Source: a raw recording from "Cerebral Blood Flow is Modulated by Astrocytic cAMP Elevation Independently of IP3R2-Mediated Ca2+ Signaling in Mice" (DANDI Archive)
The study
Astrocytes wrap the brain's blood vessels. The authors ask whether a rise in astrocyte cAMP changes vessel diameter, and whether that needs calcium release through IP3 receptor type 2 (IP3R2). bPAC, a bacterial enzyme that makes cAMP under blue light, is expressed in mouse cortical astrocytes by AAV.

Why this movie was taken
It is one of many recordings; wild-type mice given the same light pulse and startle sessions serve as comparisons. It shows an awake female IP3R2-knockout mouse, 14 weeks, with bPAC in astrocytes. Somatosensory cortex is seen from above with a one-photon macroscope. A red astrocyte calcium indicator brightens as calcium rises; vessels are dark and single cells are not resolved. Left: fluorescence. Right: smoothed change from the first 14 s (mid-grey none, white brighter, black dimmer; -20% to +20%). Blue light is on from 14.2 to 15.2 s; the even flash then is light leaking into the camera. The clip is an excerpt of 0 to 89.4 s, 0.6 s per frame, each averaging 3 raw frames. Blood volume, movement and bleaching also change brightness; motion and bleaching are not corrected. Scale not recorded. It was not chosen for what it shows and may be uneventful.

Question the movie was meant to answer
Without IP3R2, does astrocyte calcium signal or the appearance of the vessels change after the blue-light pulse, and if so when, where and in which direction?

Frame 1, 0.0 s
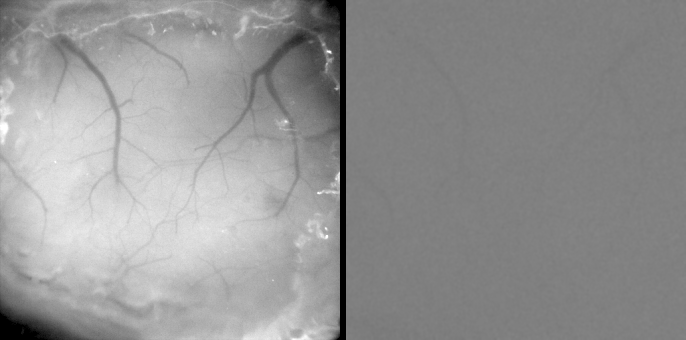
Astrocytes fill this patch of somatosensory cortex and press their endfeet against its vessels, so their internal signals sit next to the smooth muscle and pericytes that set vessel diameter. Their pooled calcium indicator makes the diffuse glow, while blood absorbs light, leaving the pial vessels as dark trunks that taper into fine branches across the surface; arteries and veins cannot be told apart with certainty here. In wild-type astrocytes, noradrenaline and other transmitters acting on Gq-coupled receptors release calcium from the endoplasmic reticulum largely through IP3R2. This mouse lacks that channel, although other routes, such as entry across the plasma membrane, could still raise calcium. Blue light will drive bPAC to make cAMP inside the astrocytes, testing whether cAMP can alter calcium or vessel calibre without IP3R2.

For now the light is off and the cortex is at rest: the change map is almost uniformly neutral, with no patch of raised calcium. The larger vessels are very faintly darker than their 14 s average, which probably reflects slightly more blood in them or a tiny shift of the brain in this awake animal. A steady glow cannot reveal the absolute calcium or cAMP level, only later departures from this baseline.

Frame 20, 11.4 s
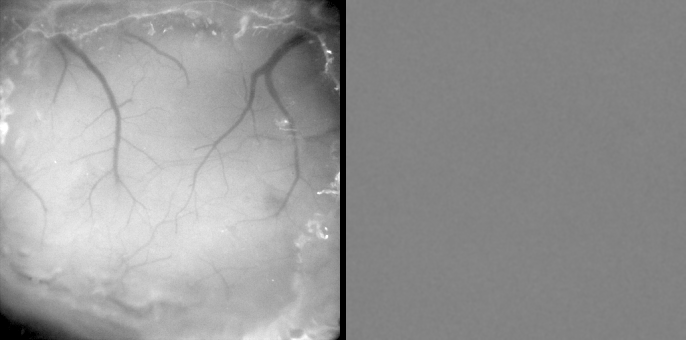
The cortex stays at rest before the light pulse, and its astrocytes show no sustained or local calcium rise. What moves is small and reverses. The large vessels, faintly darker than their average at the start, turn faintly lighter around 6 and 9.6 s, and the whole field dims by a percent or two at 7.8 s, is slightly bright by 9.6 s and is back to neutral at 11.4 s.

The vessel flicker probably reflects slow changes in the blood content of vessels, as occur with arousal and vasomotion in awake mice; the trunks hold their place and none visibly widens or narrows. The shared dip is not even: it is about twice as deep in the left and lower cortex as on the right. It could therefore include a small, synchronous dip in astrocyte calcium where the indicator glows most strongly, but blood absorption or illumination, weighted by an uneven indicator, could produce it too.

This sets the standard for what follows: a response to cAMP should outlast or exceed these swings of about 2%, or differ from them in where it is strongest.

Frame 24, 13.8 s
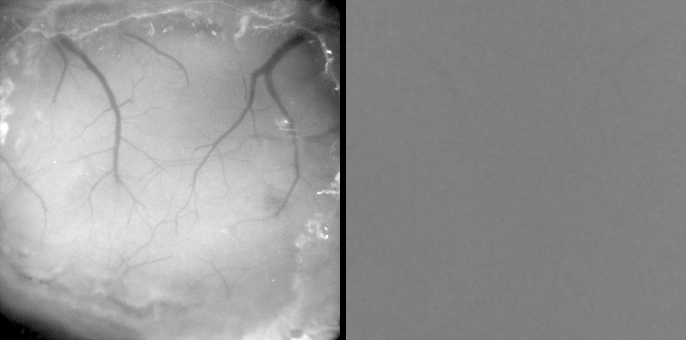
The cortex is still at rest in the last frame before the light, and its astrocytes have not raised calcium anywhere. The large pial trunks turn faintly darker than their average at 12.6 and 13.2 s while the whole field dims by about a percent, and by 13.8 s the tissue is near neutral again with only traces of the trunks left.

Vessels and tissue darkening together would fit a brief rise in blood volume, because more haemoglobin absorbs more light, and arousal or spontaneous vasomotion can cause this in awake mice. A slight movement or change of focus could do the same, and no trunk visibly widens. It happened before any blue light, so light-driven cAMP cannot be the cause. Faint vessel darkening soon after the pulse would therefore not be enough, on its own, to show a cAMP effect.

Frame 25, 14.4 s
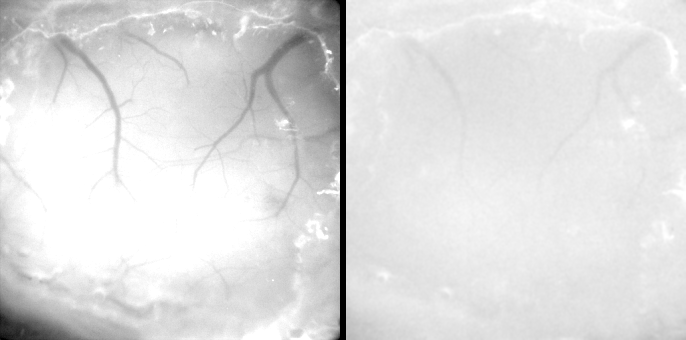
Blue light is now reaching the cortex, so bPAC in the astrocytes should be starting to turn ATP into cAMP, although nothing here reports cAMP directly. Work on bPAC elsewhere shows that it activates within a fraction of a second and stays active for many seconds in the dark, so cAMP production should outlast this one-second pulse.

The abrupt brightening of the whole field, by well over 10%, is blue light leaking into the camera and cannot be read as astrocyte calcium. The large pial trunks brighten less than the tissue around them, probably because haemoglobin absorbs blue light strongly and returns less of it. Their darker outlines in the change map therefore do not show dilation, and no trunk visibly widens or narrows. Any calcium or vessel response during the pulse is masked, so the test begins once the light goes off.

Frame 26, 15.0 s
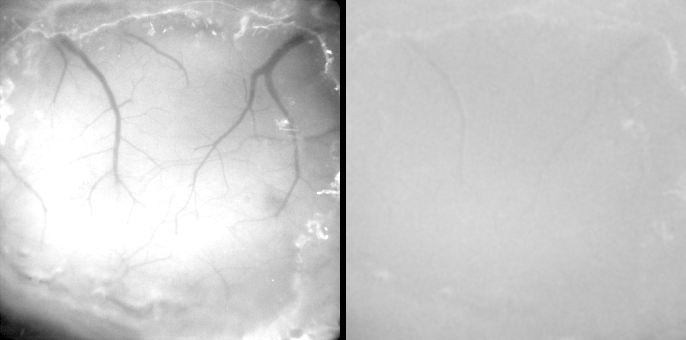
The blue pulse is ending, and bPAC should have been making cAMP in the astrocytes for most of a second. The whole field is still roughly 12% above baseline, though clearly less than about 16% at 14.4 s. This frame averages raw frames from around the moment the light switches off, so a partial leak explains most of the drop. The drop is not quite even, however: the left and lower cortex stays one to two percent brighter than the upper right, where at 14.4 s they matched. The astrocytes there may already be starting to raise calcium under the leak, although leftover light or a direct effect of light on the indicator could also leave such a gradient.

Fine pial branches stand out again because the glare over them has weakened; blood has not newly entered them, and the trunks keep the same width. Their remaining dark outlines in the change map fit haemoglobin absorbing the leftover blue light. If cAMP acts through PKA or Epac on calcium or vessel tone, the effect would probably take seconds, so the fully dark frames ahead are the first real test.

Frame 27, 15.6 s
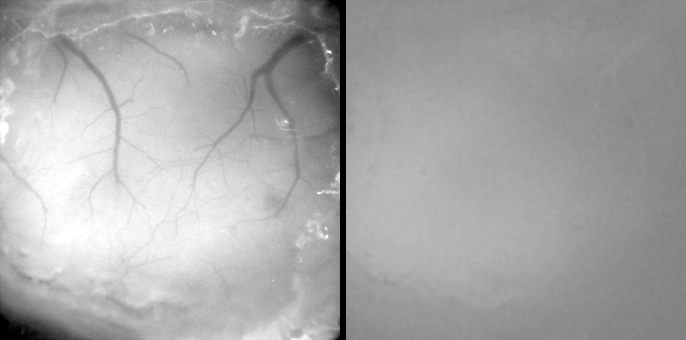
The light is off, so cAMP already made by bPAC should now be acting inside the astrocytes, and the cortex has not returned to rest. A broad glow remains, about 7-8% in the left and lower part of the exposed cortex but only about 3% toward the upper right, falling off sharply at the lower edge of the exposed tissue. Much of the previous brightness vanished within one frame, which supports light leak, but this uneven remainder should contain no leak if the light stopped at 15.2 s.

An early calcium rise that does not need IP3R2 could cause it. So could the indicator itself: one red indicator, R-GECO1, is reversibly brightened by blue light without any calcium change and recovers with a half-life under a second (PMC3586699). Such a photoeffect should only fade, whereas a cell response could grow.

The dark trunk outlines have gone, with only faint lighter traces over the upper-right branches, within earlier flicker. No trunk visibly changes width.

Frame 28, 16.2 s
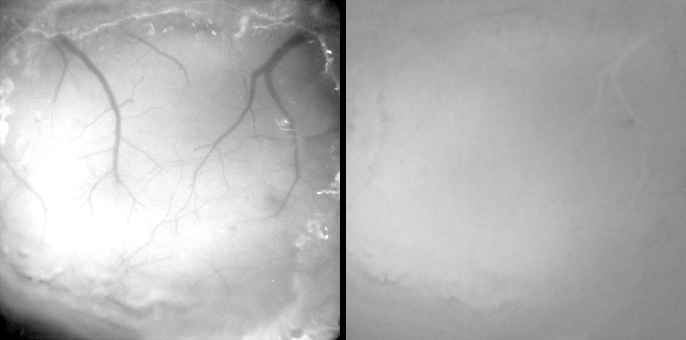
The astrocytes' calcium signal is now growing after the light has gone off, the first sign of a cellular response rather than leftover light. Within one frame the glow strengthens from 7-8% to over 11% in the left and lower cortex, far beyond the resting swings. The upper right rises in step, from about 3 to 5%, and so does the fainter signal past the lower edge, which may be scattered light. The pattern therefore grows everywhere in proportion rather than spreading from one place. This growth weakens the photoeffect as the main cause, although it may have contributed at 15.6 s.

The likely reading is calcium rising in many astrocytes together by a route that does not need IP3R2, such as entry across the plasma membrane or another release channel, probably promoted by cAMP. Uneven bPAC or indicator expression, or uneven light, could explain the gradient. Arousal triggered by the flash remains possible.

The upper-right trunk and its branches turn lighter than their surroundings, which could mean less blood in them or endfoot calcium. No trunk visibly narrows, so constriction is not established.

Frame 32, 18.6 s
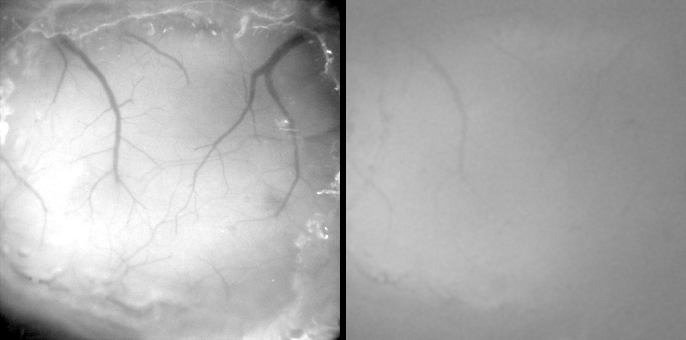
The astrocytes' calcium signal has peaked and is starting to fall. It reaches its maximum at about 16.8 s, in the left and lower cortex, holds nearly level to 17.4 s, then loses several percent by 18.6 s while staying well above rest. So the rise took about a second or two and the decline is slower, plausibly as calcium is pumped out or back into stores.

The vessels now change in the opposite direction. The lighter upper-right traces vanish, while the left trunk turns darker than its surroundings from 17.4 s and deepens through 18.6 s, joined by the vessel near the left edge and, faintly, the upper-right trunk. Because the trunk had no such outline when the glow was strongest, a brighter background alone does not explain it. More blood in these vessels is likely, probably through dilation, though no widening is resolved. Added haemoglobin could also account for part of the tissue dimming. cAMP-dependent signalling and flash-evoked arousal both remain possible causes.

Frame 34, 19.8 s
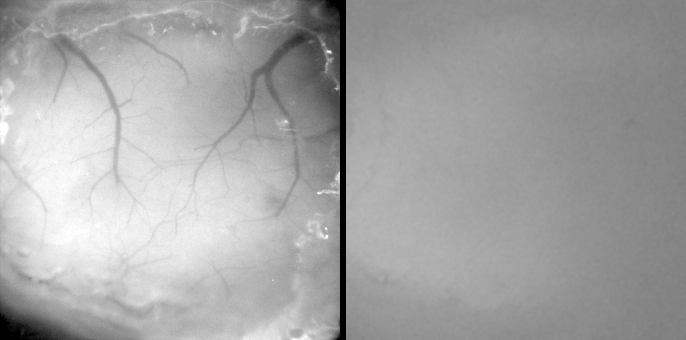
The astrocytes' calcium signal keeps falling, and the brief vessel change ends before it does. The glow loses two to three more percent across the left and central cortex and is now about half its peak, with the left edge and lower cortex staying brightest and the right side nearest to rest. Every region declines in proportion, without spreading, so the astrocytes are probably clearing calcium in place, although added blood in the tissue could contribute to the dimming.

The left trunk's dark outline weakens at 19.2 s and is nearly gone by 19.8 s, along with nearly all of the outline of the vessel near the left edge. Any extra blood in these vessels therefore lasted only about two seconds. The darkening was still about twice as deep as the strongest one at rest, so a brief vascular response to the pulse is plausible, though spontaneous or arousal-linked vasomotion cannot be excluded. Nor need it involve cAMP: blue light alone can relax arteriolar smooth muscle in mice that express no light-sensitive protein (PMC5290324). No trunk visibly changes width, so a sustained cAMP-driven calibre change is not evident so far.

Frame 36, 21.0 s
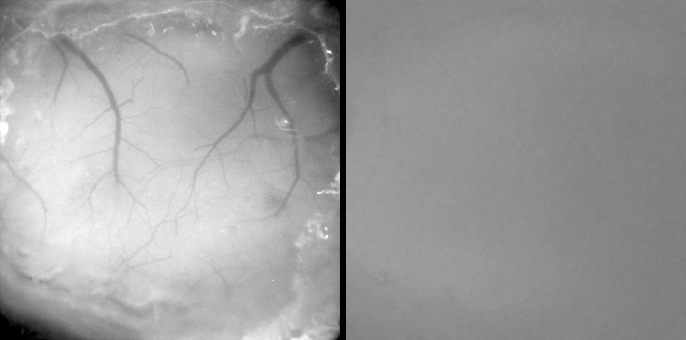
The astrocytes continue to return toward rest, and their calcium signal is now only a few percent above baseline about four seconds after its peak. The left and lower cortex, which rose most, loses about three more percent over this interval, while the right side is almost neutral. The contrast at the lower edge of the exposed cortex softens, so the glow is draining away where it arose, with no second rise or spread.

In neurons, cAMP made by bPAC after a brief flash took about 10 s to fall by half (PMC8522238), so in these astrocytes cAMP is probably still raised while calcium falls. If so, calcium is not simply tracking the cAMP level: clearance may be outpacing a brief influx or release, or a short flash-evoked arousal may have driven the rise.

The pial trunks leave no outline in the change map and keep their width, so nothing supports added blood in them now. Extra blood in unresolved capillaries could still contribute to the dimming.

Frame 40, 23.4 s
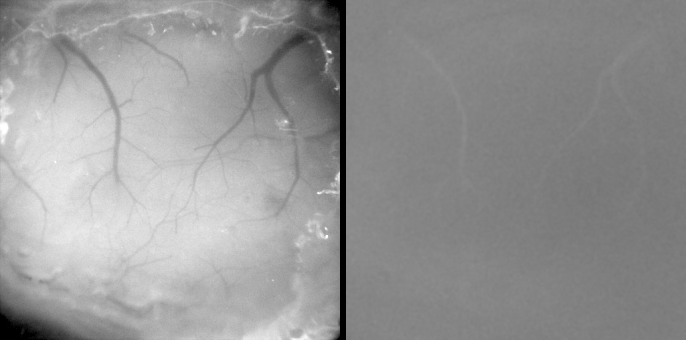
The astrocytes' calcium signal is now almost back to rest, about six seconds after its peak. The left and lower cortex loses its last few percent and the gradient across the field nearly disappears, so the response was one transient with no sustained phase, even though cAMP may still be raised.

As the glow fades, the pial vessels change again. Faint light traces appear over the left trunk and the upper-right trunk at 22.2 s, then strengthen through 23.4 s and reach their larger branches. This is the reverse of the left trunk's earlier darkening. Slightly less blood in these vessels, through mild constriction or vasomotion, would let more light through. The traces lack the paired bright and dark edges expected from a sideways shift, but a focus change remains possible. They are only about as strong as the resting flicker and no trunk visibly narrows, so a cAMP effect would need them to persist or grow.

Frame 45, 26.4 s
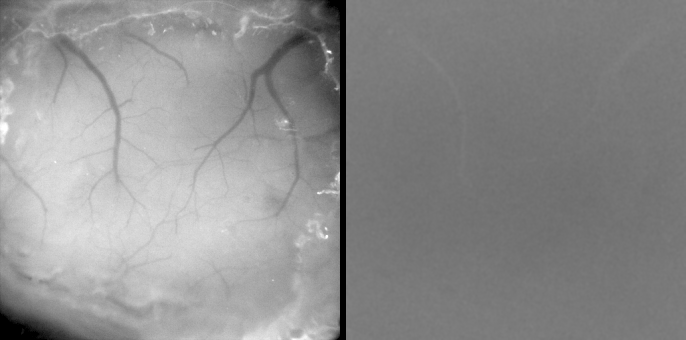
The astrocytes' calcium signal has settled to rest: the last gradient across the cortex is gone, and no patch rises again. By 26.4 s the whole field sits about a percent or two below baseline, no larger than the resting swings. Extra blood or bleaching could explain that dip, so it does not show calcium falling below its resting level.

The light vessel traces do not build steadily. They weaken at 24.0 and 24.6 s, return more strongly at 25.2 and 25.8 s in all the main trunks, several branches and the vessel near the left edge, slightly beyond the strongest resting flicker, then fade to about a third by 26.4 s, leaving a thin line over the left trunk.

The tissue is also slightly lighter when the traces are strong and darker when they fade, which fits blood content falling and refilling together, probably through vasomotion or arousal. The vessels hold their place and the left trunk does not broaden as its shadow weakens, so a sideways shift or loss of focus is a poor explanation. No trunk visibly narrows, so sustained cAMP-driven constriction is not supported.

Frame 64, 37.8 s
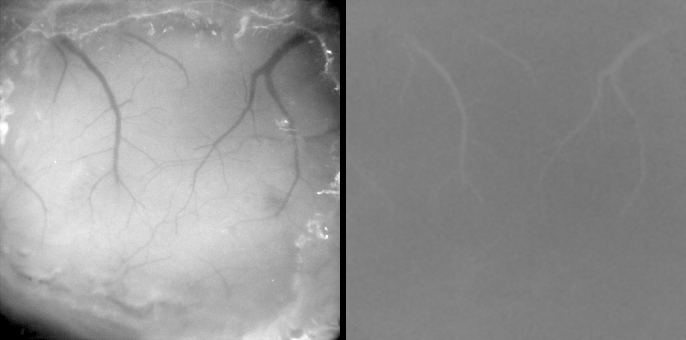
The astrocytes stay at rest: no calcium rise returns in any part of the cortex more than 20 s after the light, so the response remains a single transient. The tissue drifts between near neutral and roughly 2-3% below baseline, dimmest around 30 to 36 s and back near baseline by 37.8 s. Blood absorption and bleaching can explain this without calcium falling.

The pial vessels keep fluctuating. Their light traces are clear at 28.2 s, nearly vanish at 30.0 s, stay faint through 36.0 s, then return strongly at 37.8 s in both main trunks, their branches and the smaller surface vessels. The tissue again lightens with them, supporting shared swings in blood content, probably from vasomotion or arousal; the vessels barely shift and the left trunk keeps its width, so movement or defocus contributes little.

The traces now lean lighter than their surroundings rather than switching both ways, and at 37.8 s the left trunk is itself slightly lighter than at the start. That could mean slightly less blood, but faster bleaching in tissue than over vessels could add a similar bias. No trunk visibly narrows, so lasting constriction is still unproven.

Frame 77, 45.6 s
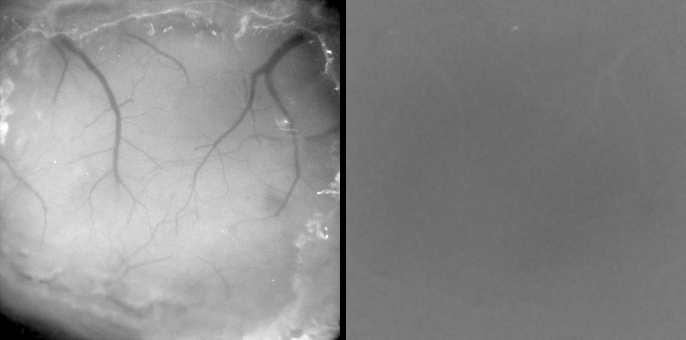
The cortex drifts through another slow swing of a few percent, with no second astrocyte calcium transient like the one after the light. The tissue recovers to neutral or one to two percent above it between 38.4 and 41 s, more on the left. A very small, brief shift of the vessels accompanies it at 39.6 s, so the mouse probably moves slightly. The tissue slips back by 43.2 s, then drops to roughly 3% below baseline at 44.4 s and stays low at 45.6 s. Recovery to baseline means bleaching alone did not cause the earlier dimming. A weak, movement-linked calcium rise around 40 s is possible, but it is within the resting swings.

During the drop the vessels' light traces vanish and the left trunk turns barely darker than its surroundings at 44.4 s, before faint light traces return. Extra blood in trunks and tissue, probably from vasomotion or arousal, fits this best, because the vessels hold their place during the drop. At 40.2 s, however, the tissue is lightest while the traces are weak, so trunks and tissue do not always change together. No trunk visibly changes width, and a swing 30 s after the pulse is hard to credit to cAMP.

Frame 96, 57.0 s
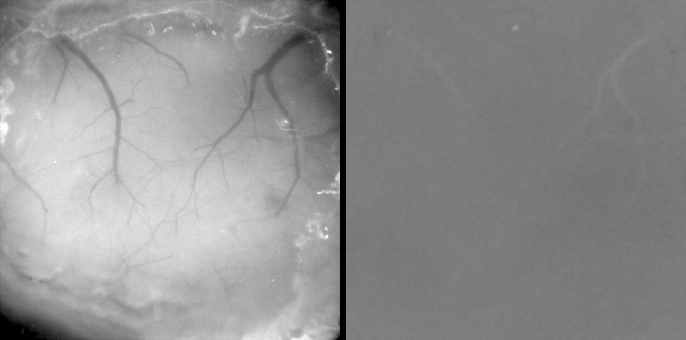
The exposed cortex goes through another slow dip and recovery, with no second astrocyte calcium transient. The tissue sinks to about 4% below baseline from 47.4 to 53.4 s, begins to recover at 55.2 s and is within about a percent of baseline by 57.0 s. The dip is weaker beyond the lower edge of the exposed cortex, so it probably arises in the tissue rather than the lamp. More blood in small, unresolved vessels could cause it, though a small fall in astrocyte calcium cannot be excluded.

The pial vessels follow the tissue in its quick changes but not in its slow level. Their light traces are clear at 49.2 s while the tissue is dim, fade by 53.4 s, return strongly at 55.2 s as the tissue recovers, then persist mainly in the upper-right vessels. At 49.2 s the left trunk is itself about 3% dimmer than at the start and looks light only because the tissue has dimmed more, so that trace does not show less blood. The return at 55.2 s, with trunk and tissue brightening together, fits blood leaving both through vasomotion or after arousal. No trunk visibly narrows, so a cAMP-driven constriction remains unsupported.

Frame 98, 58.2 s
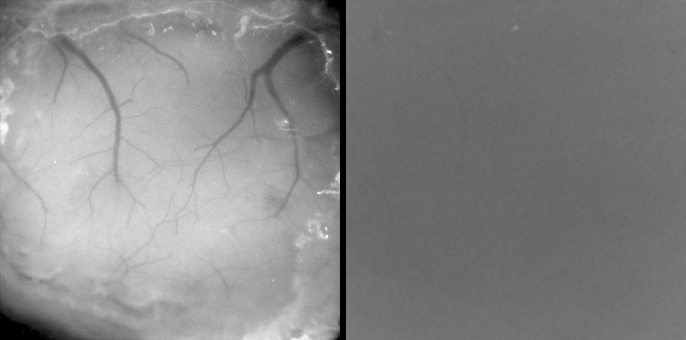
The cortex drops quickly into another dip, most likely because more blood enters its vessels and tissue, while its astrocytes show no new calcium rise. The recovery noted at 57.0 s does not hold: the tissue falls from about 1% below baseline to roughly 3% below by 58.2 s, less so beyond the lower edge of the exposed cortex.

The light vessel traces nearly vanish by 57.6 s, lingering only faintly at the upper right. By 58.2 s a thin, barely darker line follows part of the left trunk. This repeats the drop at 44.4 s, so vessels and tissue do sometimes change together, as extra haemoglobin in both would predict. Arousal or vasomotion could drive it; the vessels hold their place and width throughout, so a shift or focus change is unlikely. No trunk visibly widens, and more than 40 s after the pulse, nothing ties this swing to cAMP.

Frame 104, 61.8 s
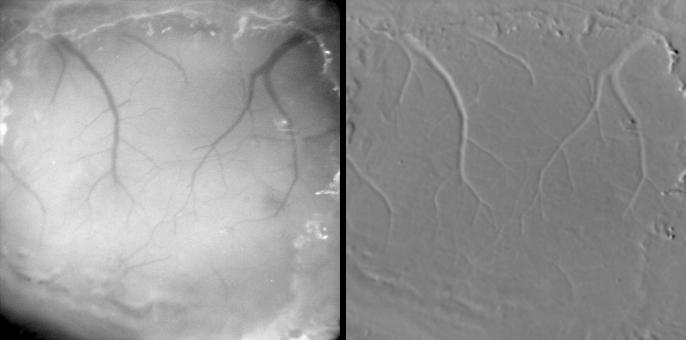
The mouse most likely moves at 61.8 s and shifts its head under the objective, so the sudden vessel pattern does not show constriction. Until then the cortex recovers slowly: tissue is lowest, roughly 4% below baseline, around 58.8 s and edges upward through 61.2 s, while light traces grow gradually over the left trunk and then the upper-right vessels. That slow phase fits blood content easing back, probably through vasomotion, because the vessels hold their place during it.

Within the next frame every vessel becomes strongly lighter, with a darker edge along one side of the left trunk and paired bright and dark edges on the debris at the cortical margin. Vessels and margin debris are displaced by nearly the same amount, so the head and window move together rather than the brain sliding beneath the skull, and the fine branches blur for a moment.

Tissue also jumps to about baseline. Arousal with movement could be starting an astrocyte calcium rise, but movement alone could do this; the next frames must separate them.

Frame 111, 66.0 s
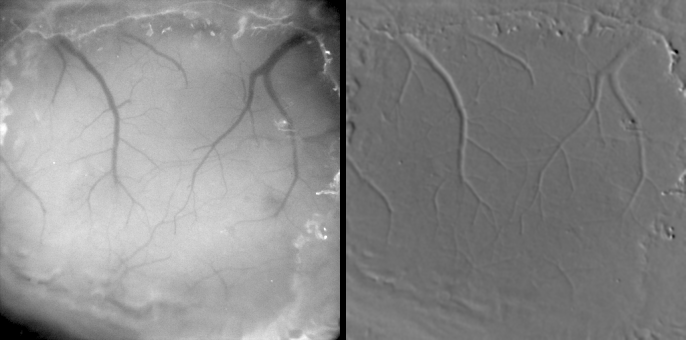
The cortex settles in a slightly displaced position after the jolt, and the tissue then dims, most likely because blood volume rises once the mouse has moved. The vessel outlines and their paired bright and dark edges persist through 66.0 s, so the shift has not reversed. Fine branches look crisp again, so the blur was brief. No trunk visibly changes width.

The tissue first edges up to about a percent above baseline at 63.0 s, then falls to roughly 3% below by 66.0 s, less so beyond the margins of the exposed cortex. The vessels' light outlines weaken during the same fall, in both main trunks and near the left edge, while their position stays fixed. Trunks and tissue darkening together is what added haemoglobin predicts, and movement alone does not explain it. Movement and arousal in awake mice commonly increase cortical blood volume within a few seconds, which fits the delay here.

The astrocytes may have raised calcium slightly around 63 s, but that peak is within the resting swings and far below the response after the light.

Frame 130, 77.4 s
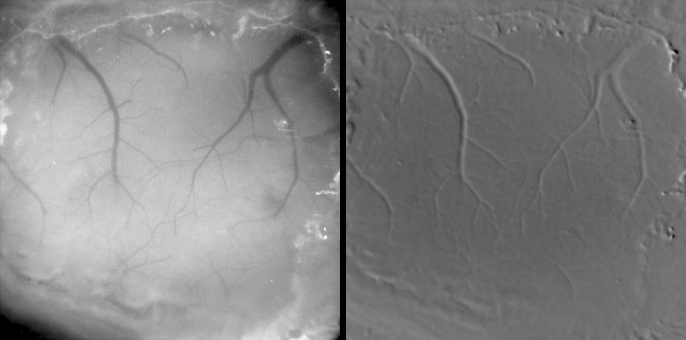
The cortex stays in a long, shallow dip, and its astrocytes raise no calcium anywhere after the jolt. The exposed tissue reaches about 4% below baseline by 66.6 s and then sinks only slowly, to roughly 4-5% below between 72.0 and 75.6 s, with at most a slight recovery by 77.4 s. Tissue beyond the lower edge changes less, which argues against the lamp.

The pial trunks part company with the tissue. Their light outlines, weakest at 66.0 to 66.6 s, regain strength by 67.8 s and then stay nearly constant, so any extra blood in the trunks after the movement lasted only a couple of seconds. The tissue does not recover with them. Gradual bleaching of the indicator, blood in unresolved small vessels and a small fall in astrocyte calcium could each keep it dim.

The one-sided dark edges remain, so the head has probably not returned to its original position, and this offset hides very small changes in vessel calibre. No trunk visibly changes width, so a late cAMP effect on calibre remains unsupported.

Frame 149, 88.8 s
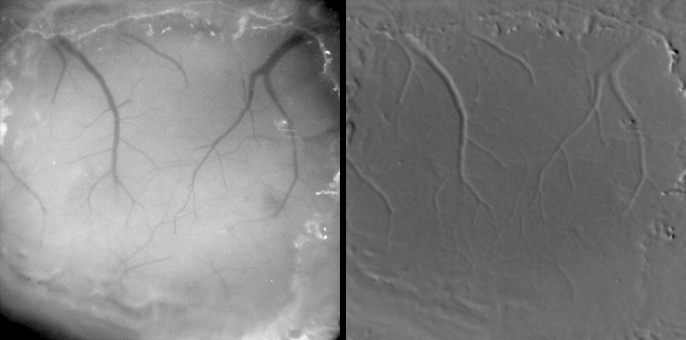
The cortex stays in the same shallow dip through 88.8 s, and its astrocytes raise no new calcium. The tissue hovers around 4-5% below baseline with quick swings of one to two percent, lightest near 79.8, 85.8 and 87.6 s and low again at 88.8 s. A dip that has now lasted over 20 s without recovering fits gradual indicator bleaching better than one brief rise in blood volume, although slow vascular changes and a small fall in astrocyte calcium remain possible.

The pial vessels keep the one-sided edges left by the jolt, and no trunk visibly widens or narrows. Their light outlines brighten and fade with the tissue swings, strongest near 79.2 s and weakest near 81.0 s, so small shared changes in blood content probably continue as they did before the light.

Over the whole excerpt, the only calcium change clearly above the resting swings is the single transient after the light, strongest in the left and lower cortex. It suggests that calcium can rise without IP3R2, but this recording cannot separate cAMP from flash-evoked arousal or a direct light effect on the indicator. It shows no lasting vessel change that can be tied to cAMP.

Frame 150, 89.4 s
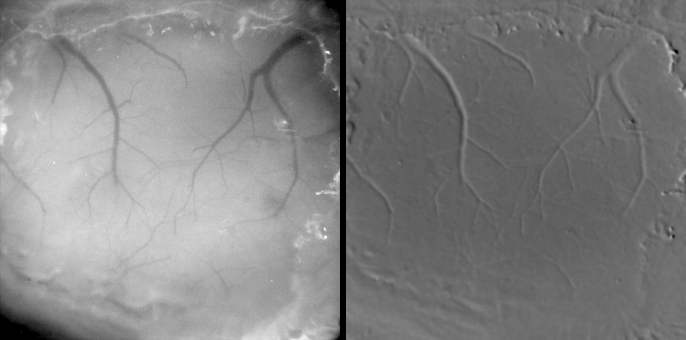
The cortex does not visibly change in this last frame: its astrocytes raise no calcium, the tissue stays roughly 4-5% below baseline, and the pial vessels keep both their width and the one-sided edges left by the jolt. The slight differences along the finest branches are no larger than the flicker between neighbouring frames.

The excerpt therefore ends about 74 s after the pulse with no delayed calcium wave and no late vessel response that can be resolved. In neurons, cAMP made by bPAC after a brief flash fell by half in about 10 s (PMC8522238); if phosphodiesterases work at a similar pace in these astrocytes, most of it has gone by now, though nothing here measures it. The uncorrected offset could still hide a small change in vessel calibre, so the absence of a visible vessel effect is not proof that cAMP has none without IP3R2.

